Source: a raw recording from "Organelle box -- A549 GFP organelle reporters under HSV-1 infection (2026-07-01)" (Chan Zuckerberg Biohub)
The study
Live A549 human lung adenocarcinoma cells, each well carrying one GFP-tagged organelle marker, are filmed uninfected or with mCherry-tagged herpes simplex virus 1 (HSV-1) at MOI 3, to record organelles and cell shape over time.

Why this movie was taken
It is one of 16 fields of infected well B2 with the chromatin marker; 9 fields of well A2 are the uninfected control. It was not chosen for what it shows and may be uneventful. Top left: GFP-tagged H2BC21 (chromatin), a maximum projection that may not span the cells' whole depth. Top right: label-free phase, one plane. Bottom left: the virus's mCherry, which fills infected cells, one plane. Bottom right: Hoechst (DNA), one plane. Spinning-disk confocal, 0.351 µm per pixel. Seven frames, at 0, 3, 6, 9, 12, 15 and 18 h after virus was added; cells can move, divide or detach unseen between them. Contrast is fixed, with gamma 0.7 on fluorescence; the brightest parts can saturate. Bleaching, drift and focus are uncorrected. Fields of one well may overlap and are not independent replicates.

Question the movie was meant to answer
Do the chromatin marker, DNA stain, viral mCherry signal and cell shape change over 18 h after virus is added, and if so when and in which cells?

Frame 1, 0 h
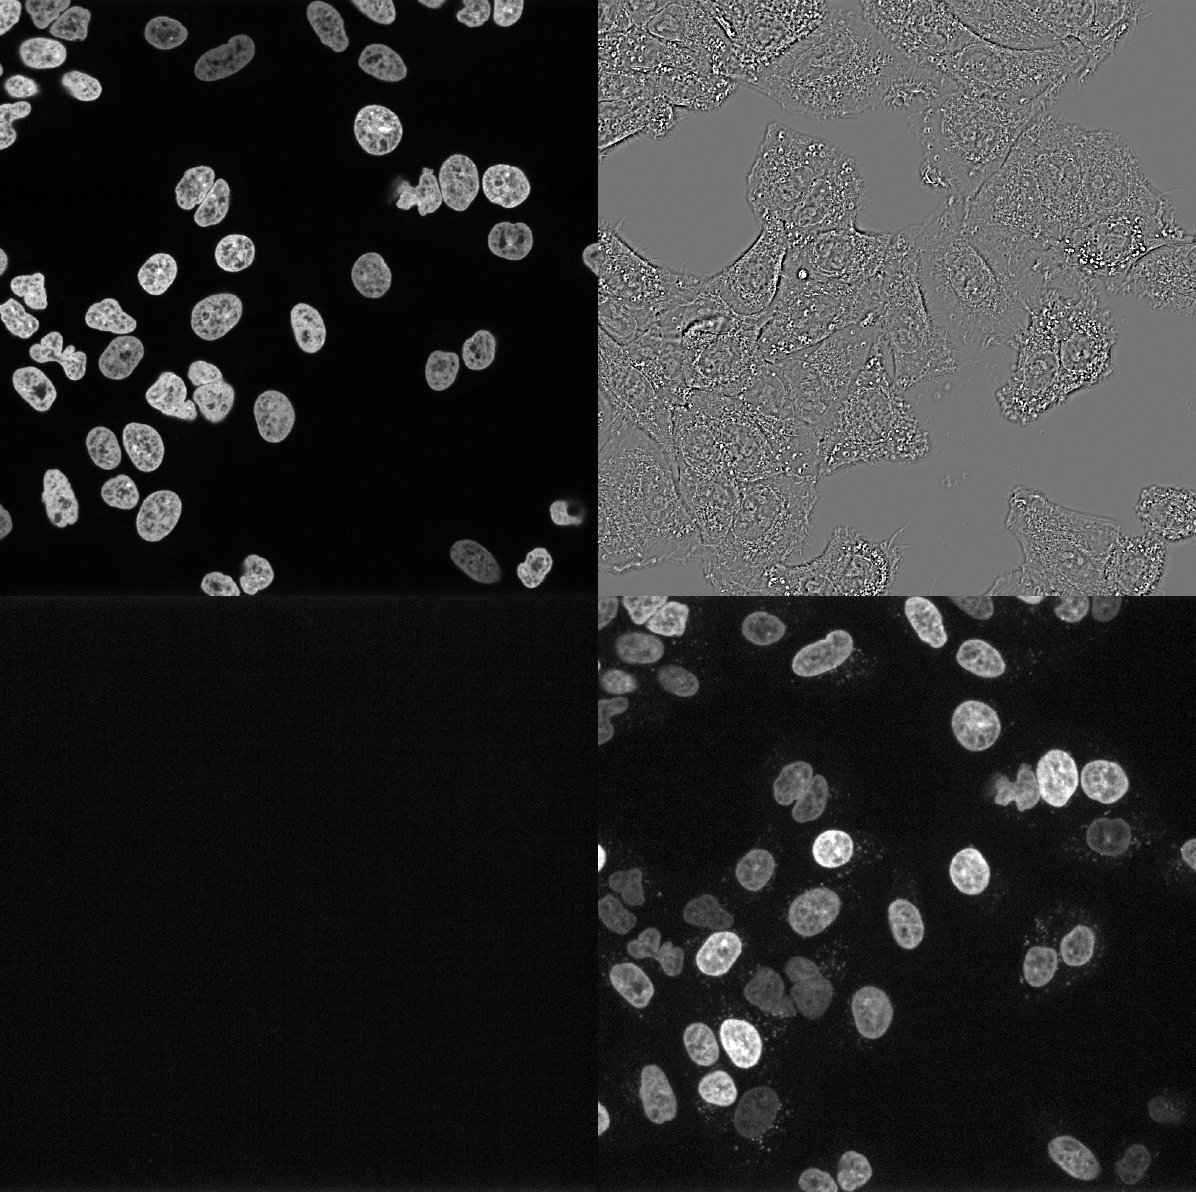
These A549 cells are lung adenocarcinoma epithelium whose chromatin carries GFP-tagged H2BC21, a core histone in the nucleosomes that wrap DNA. At 0 h they look like an uninfected interphase population: the histone fills each nucleus in a mottled texture, with denser chromatin patches and dark holes that are probably nucleoli. No condensed mitotic plates are evident. Several nuclei are lobed or fragmented-looking, so irregular nuclear shape here predates any viral effect. The cells lie flat and spread in contacting islands with bare substrate between them, their cytoplasm full of granules.

Hoechst marks the same nuclei but varies severalfold between neighbours whose H2B differs much less. DNA content alone is unlikely to explain that; uneven dye uptake or efflux, which A549 cells are known for, probably contributes, along with focal position in the single plane. Faint cytoplasmic Hoechst puncta may be dye held in vesicles.

HSV-1 delivers its genome into the nucleus, where, in other work, replication compartments expand and push host chromatin toward the nuclear edge. The experiment asks whether that happens here, and in which cells. The viral mCherry channel is at background, as expected before viral genes are expressed; it cannot show which cells virus has already entered.

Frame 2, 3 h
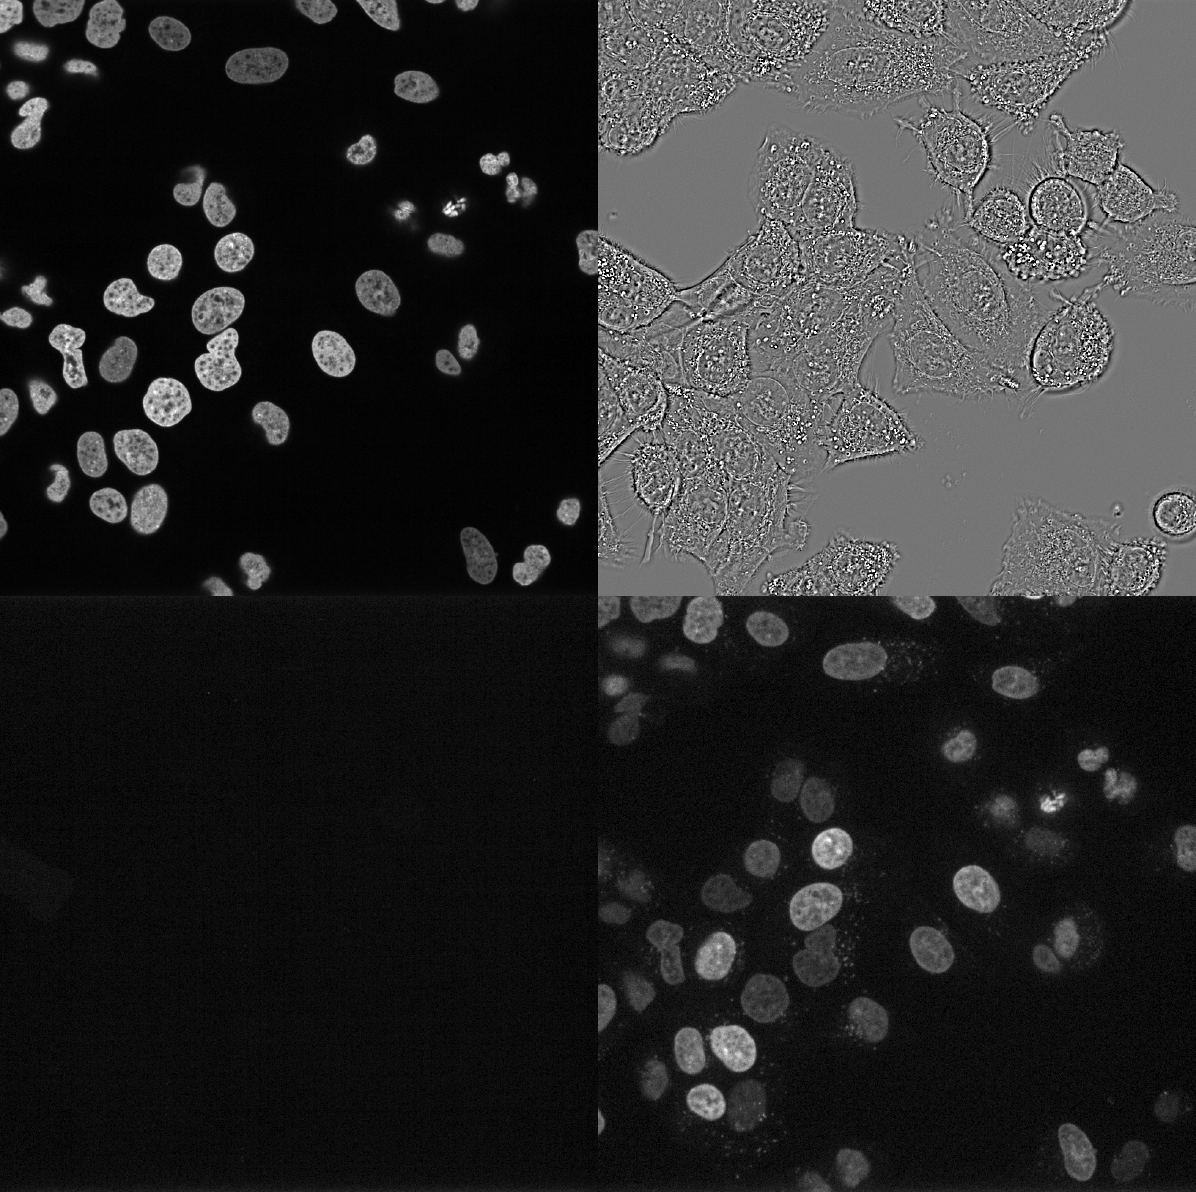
Many cells have begun pulling in their edges by 3 h, well before most make detectable viral protein. In the upper right group, flat, spread neighbours have become compact, with bright phase rims and thin retraction fibres, and their nuclei are smaller; others elsewhere do the same, while much of the central island stays spread. Uninfected fields stay flat over the same hours, with nuclei of nearly unchanged median area, so early HSV-1 disruption of actin and adhesion is plausible. Two other fields of the infected well have changed little yet, however, so local motility remains possible.

One rounded cell in that group has its H2B and Hoechst in separate bright rods, best explained as condensed mitotic chromosomes, though apoptotic condensation cannot be excluded from this frame alone. Its clumpy-nucleus neighbour is less clear.

Viral mCherry is just above background in one cell at the left edge and fainter still in the clumpy-nucleus cell, probably the first detectable viral expression here. Several central nuclei show small, round H2B-poor holes in more even chromatin. Holes are no denser than at 0 h or in uninfected nuclei, so nucleoli are a likelier reading than early replication compartments, and no chromatin is clearly pushed to the nuclear edge.

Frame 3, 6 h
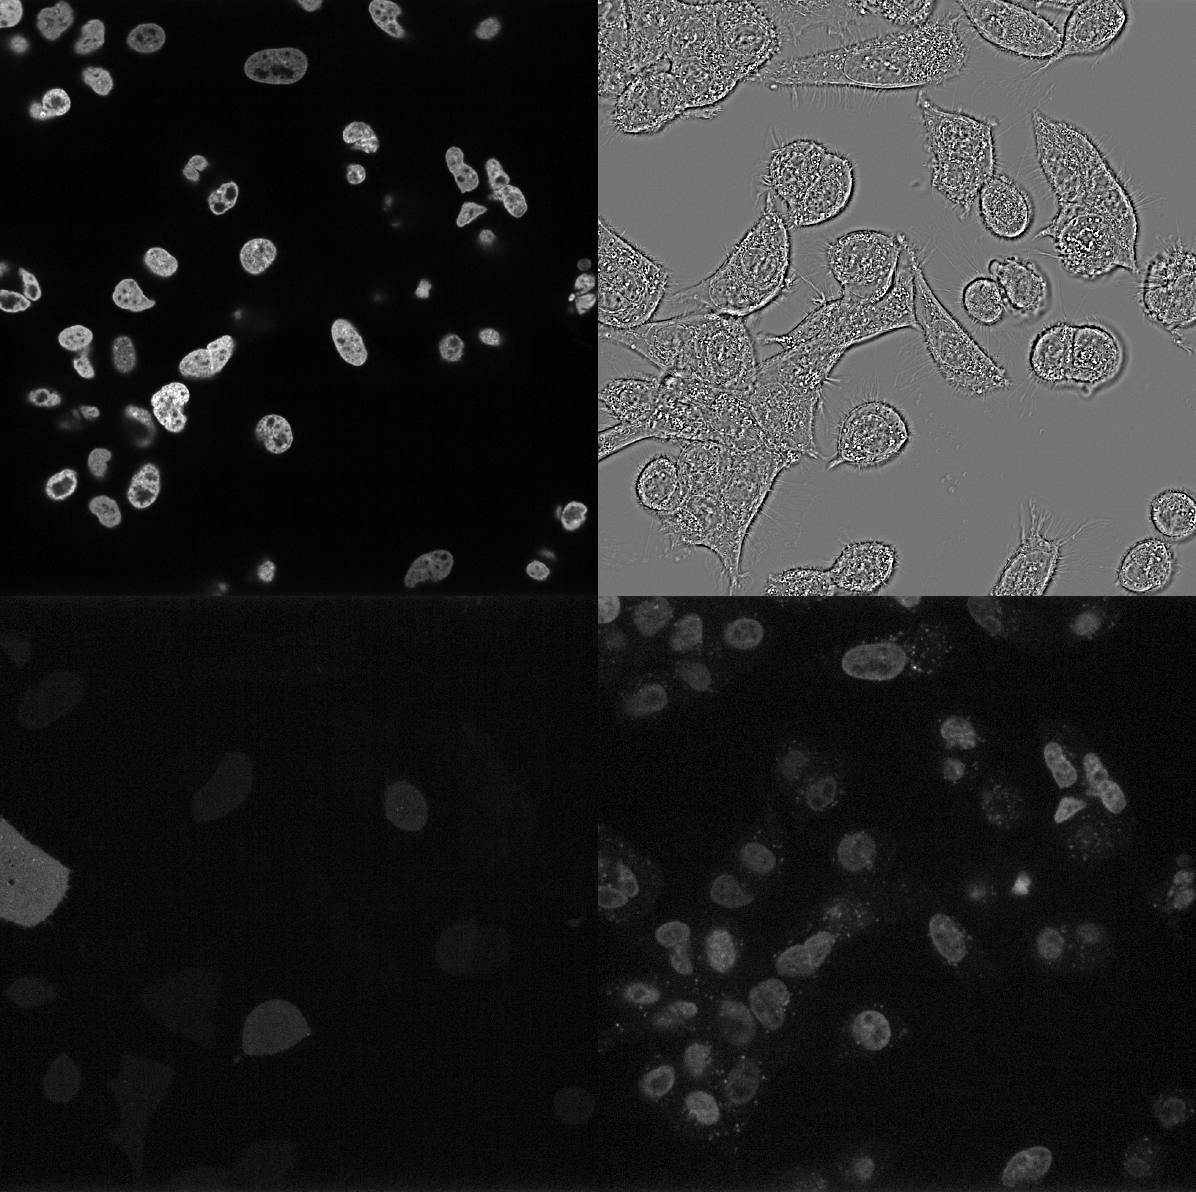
Infection has become productive in a growing but unequal subset, and host chromatin is being reorganised inside many of these nuclei. Viral mCherry has risen strongly in the left-edge cell that showed it first, clearly in a few others, and faintly in several more; about a third of nuclei now lie above background. The left-edge cell and several other expressers have large H2B-poor voids bounded by a chromatin rim, best explained by viral replication compartments expanding and pushing nucleosomes outward. The island nuclei with many small holes at 3 h mostly remain mottled, so those holes need not have been compartments. The match with mCherry is also imperfect: a large nucleus near the top has sizeable voids with barely detectable mCherry, so chromatin change may precede visible reporter.

Rounding and retraction now extend into the central island, opening gaps between cells, including many with little mCherry, while uninfected fields keep spreading at this age. Hoechst has dimmed to roughly a third of its starting level, further than in uninfected cells, but rounding also lifts nuclei out of its single plane.

Near the group that held the rod-bearing cell, a blebbing cell with compact, Hoechst-bright chromatin now touches a small round cell. Blebbing, condensed daughters at the end of mitosis would look like this; apoptosis would too, and the cells' identity is inferred.

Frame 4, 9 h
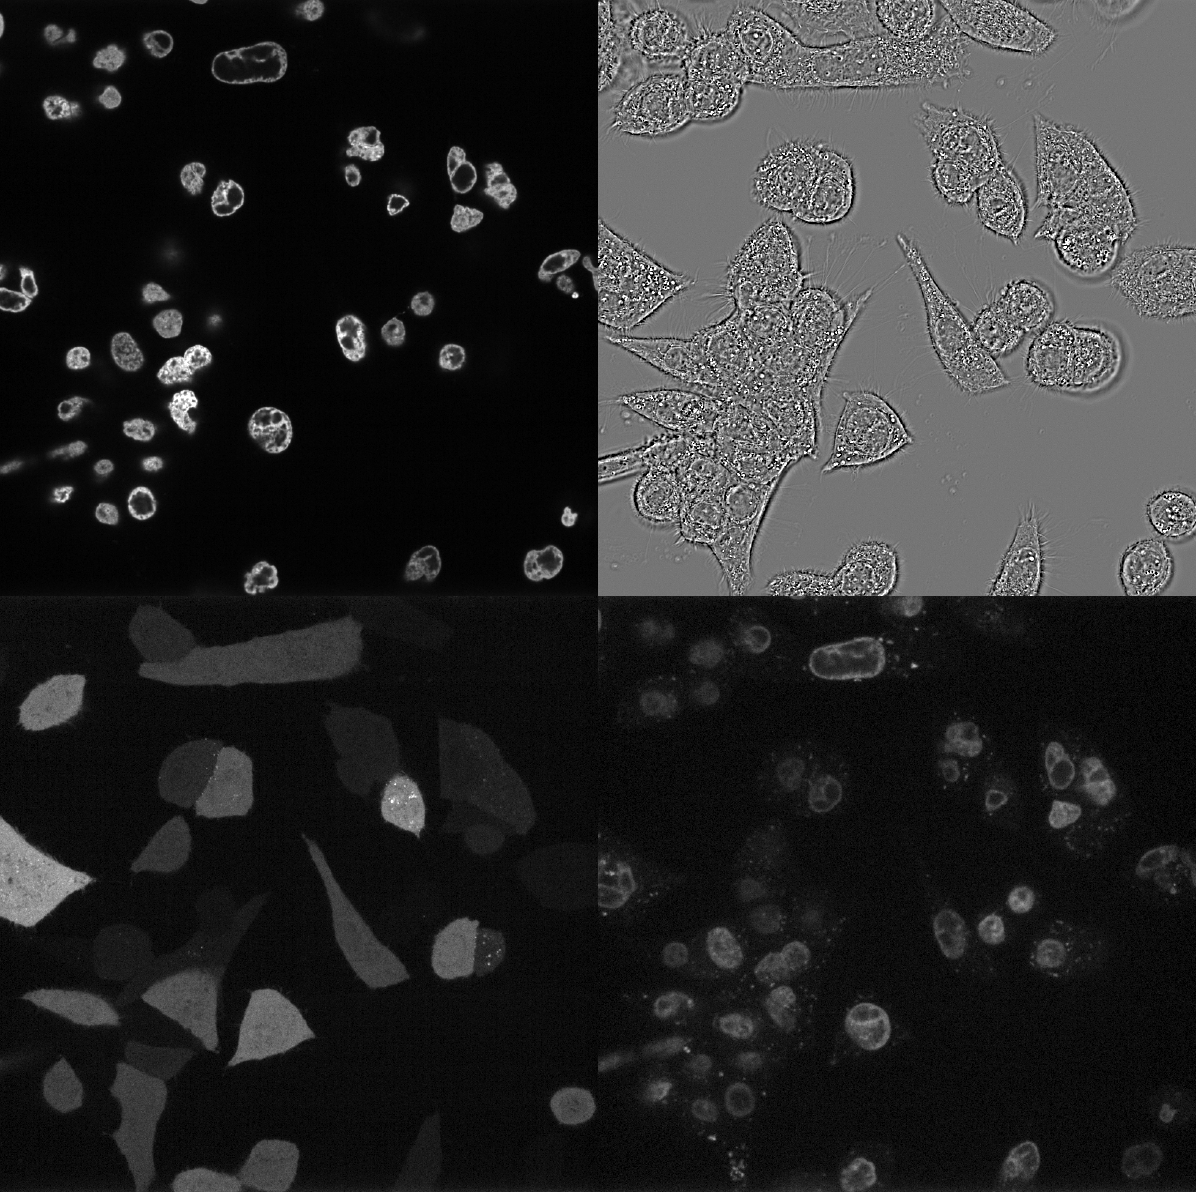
Viral gene expression has spread to most of this field by 9 h, and marginated host chromatin is now common. Viral mCherry fills many cells that were near background at 6 h, but severalfold differences between touching neighbours suggest infection is still staggered. The large top nucleus, which had voids before clear mCherry, has grown from about 250 to 340 µm² in outline and is nearly empty of H2B inside a thin rim, while its cell expresses moderately. An upper-right nucleus and one in the far-right cell have large voids despite weak mCherry. All support replication compartments enlarging ahead of strong reporter signal. Hoechst marks the same rims, so host DNA moves with the histone rather than H2B alone being lost, but more Hoechst than H2B remains in the top nucleus's interior. Several island nuclei with little mCherry stay mottled.

Bright mCherry puncta in a few cells could be viral assemblies or vesicles. Rounding is not one-way: the strong expresser beside the island has re-spread into an angular shape.

Where the blebbing cell lay, two intact, mCherry-poor cells have small round nuclei closely matched in size, H2B and Hoechst, joined by a thin, beaded H2B thread. This is best explained as recent division with a chromatin bridge: a cell already in mitosis early in infection probably completed it, imperfectly.

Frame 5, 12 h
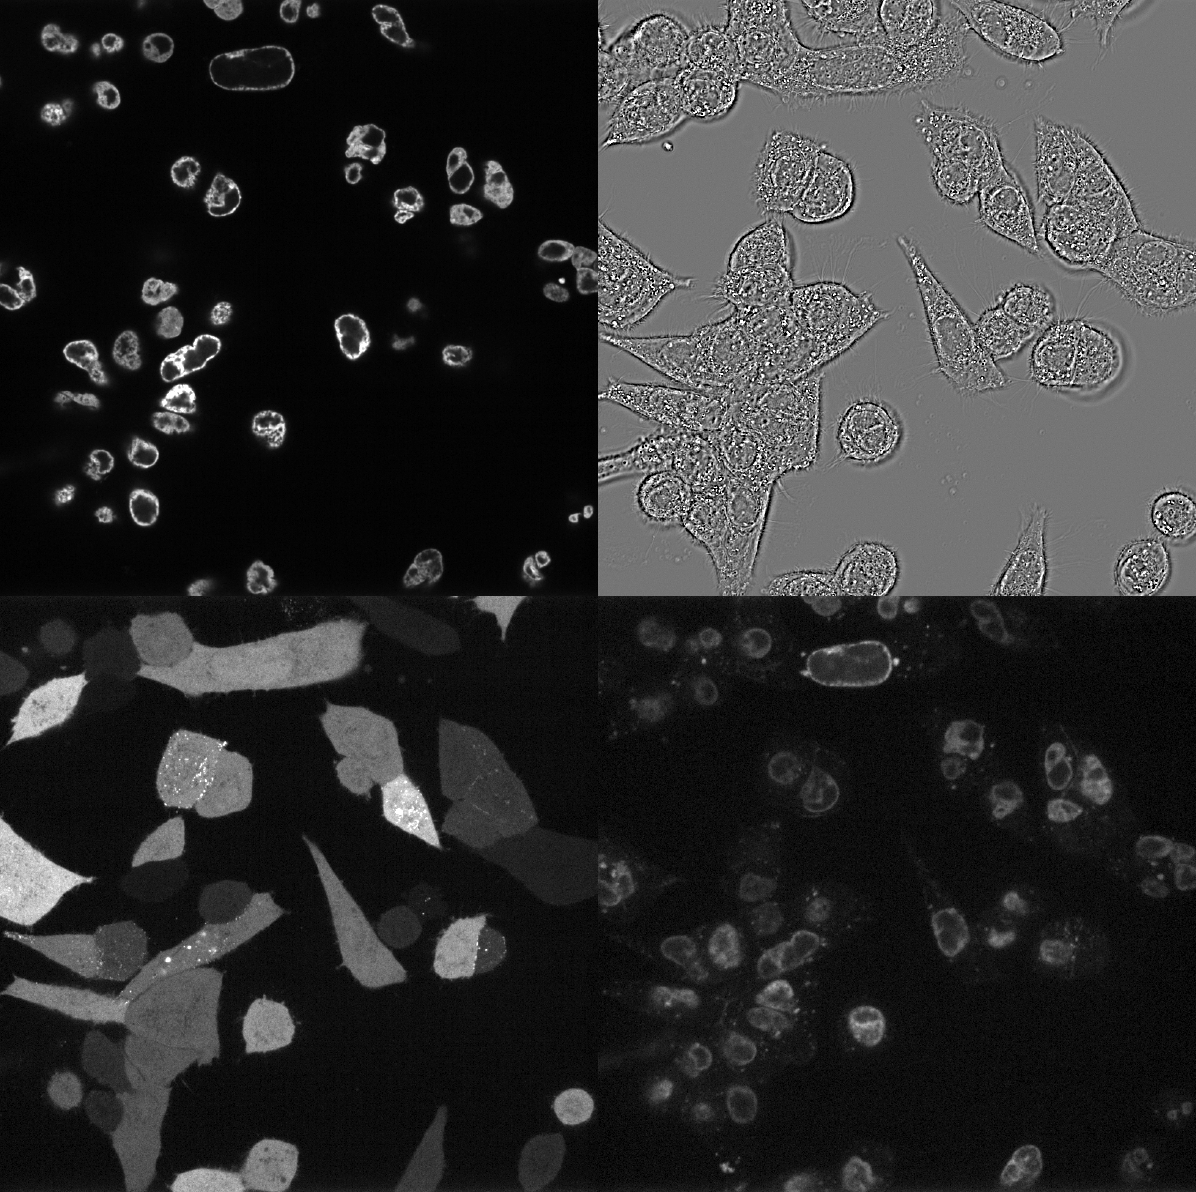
Late-starting cells are catching up, so by 12 h nearly every cell expresses viral mCherry. The signal rises sharply in the long top cell and in several upper-right and island cells, and even the left-edge early expresser gains roughly half again, so viral protein is still accumulating there. The two probable sister cells lag far behind. Chromatin follows: several formerly mottled island nuclei, including a bilobed one, now have large voids with H2B rims. The large top nucleus has widened to about 420 µm² and lost most of its internal H2B strands, leaving a thin shell. Hoechst marks the shell too, but its interior keeps about a third of the rim's Hoechst signal against about a tenth for H2B, consistent with histone-poor viral DNA in replication compartments filling it.

mCherry puncta have multiplied. At 9 h they lined a dim cell's contact with a brighter neighbour; that cell is now bright and full of them. Viral spread or uptake across the junction is possible, but delayed infection plus vesicle or viral assembly would look similar.

The strong expresser beside the island has rounded again, with a smaller nucleus. Near the lower-right edge, two nuclei appear in separate pieces. One was a single, large, void-containing nucleus at 9 h, its pieces are rimmed rather than condensed, and both cells are intact, so lobed nuclei cut by limited depth are likelier than apoptotic fragments.

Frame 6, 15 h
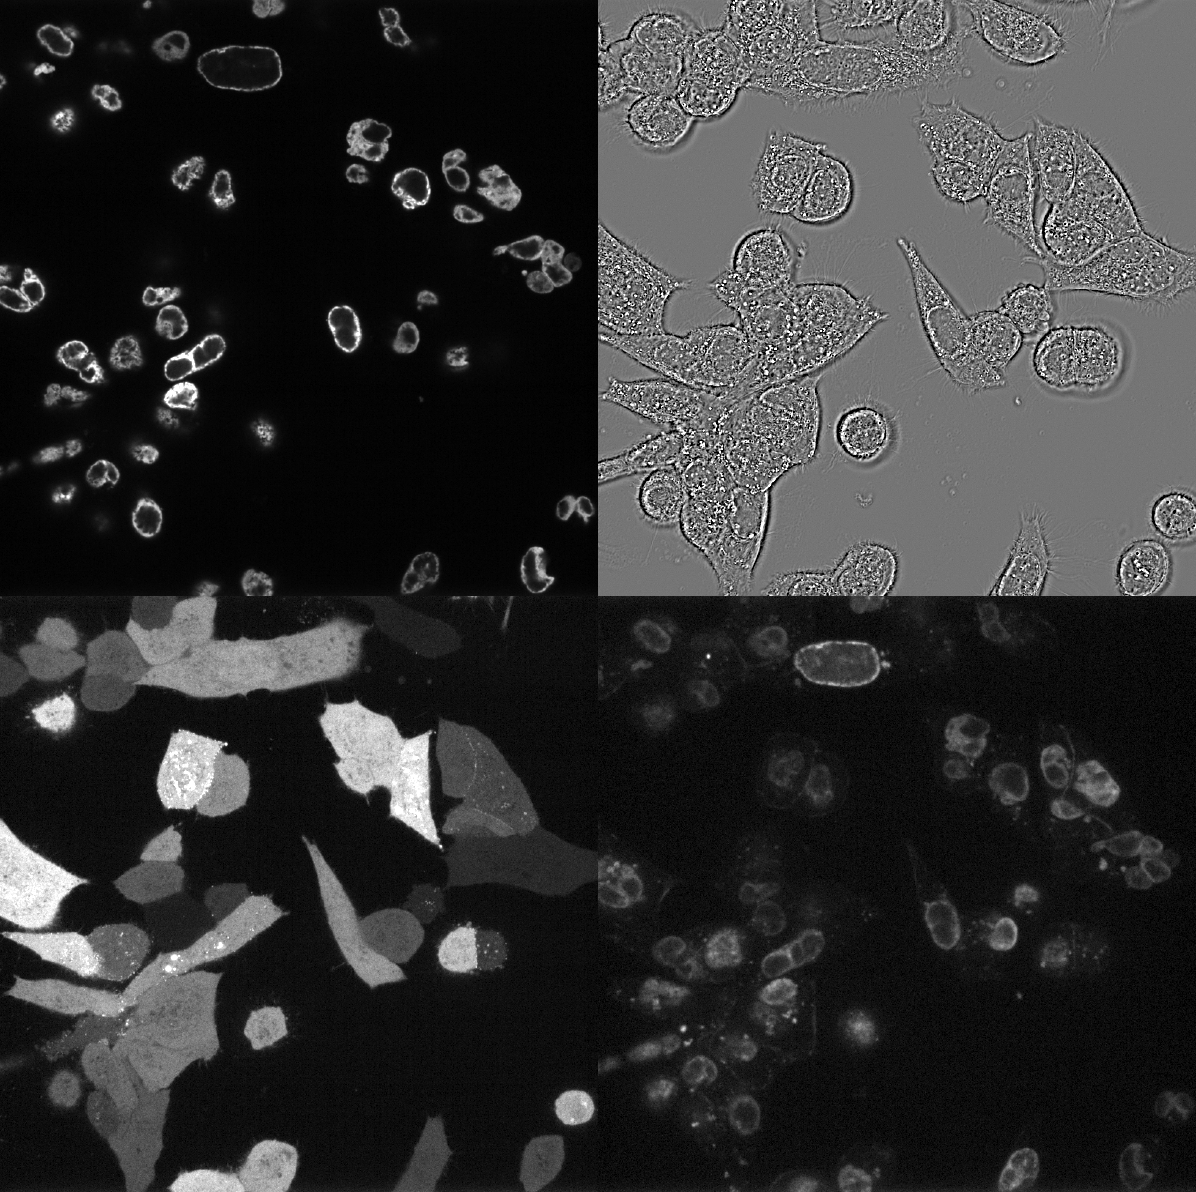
Infection is deepening unevenly: some cells surge in viral expression while others stall. mCherry more than doubles in the large angular upper-right cell, in the punctate cell of the central pair and in one island cell, whereas the long top cell barely changes and the far-right cells stay dim. The bright upper-right cell's nucleus, already hollow at 12 h, opens further from about 120 to 170 µm² with a thin H2B and Hoechst rim, consistent with expanding replication compartments. The large top nucleus keeps its size, so its swelling has levelled off.

The bright–dim pair right of the spindle cell keeps a sharp boundary, arguing against free cytoplasmic mixing or fusion. The dim partner's puncta could therefore be uptake or cell-to-cell spread, but its own vesicles or viral assemblies remain possible. The spindle cell's round neighbour, one of the probable sisters, is now gaining viral protein.

A bright, spread upper-left cell has rounded up, and the already rounded cell beside the island has a smaller, clumpier nucleus, perhaps partly from focal depth. Cells remain attached, without clear lysis. A lower-right nucleus that appeared in pieces at 12 h is again a single large nucleus with a void, as expected if its lobes had been cut by the imaging depth.

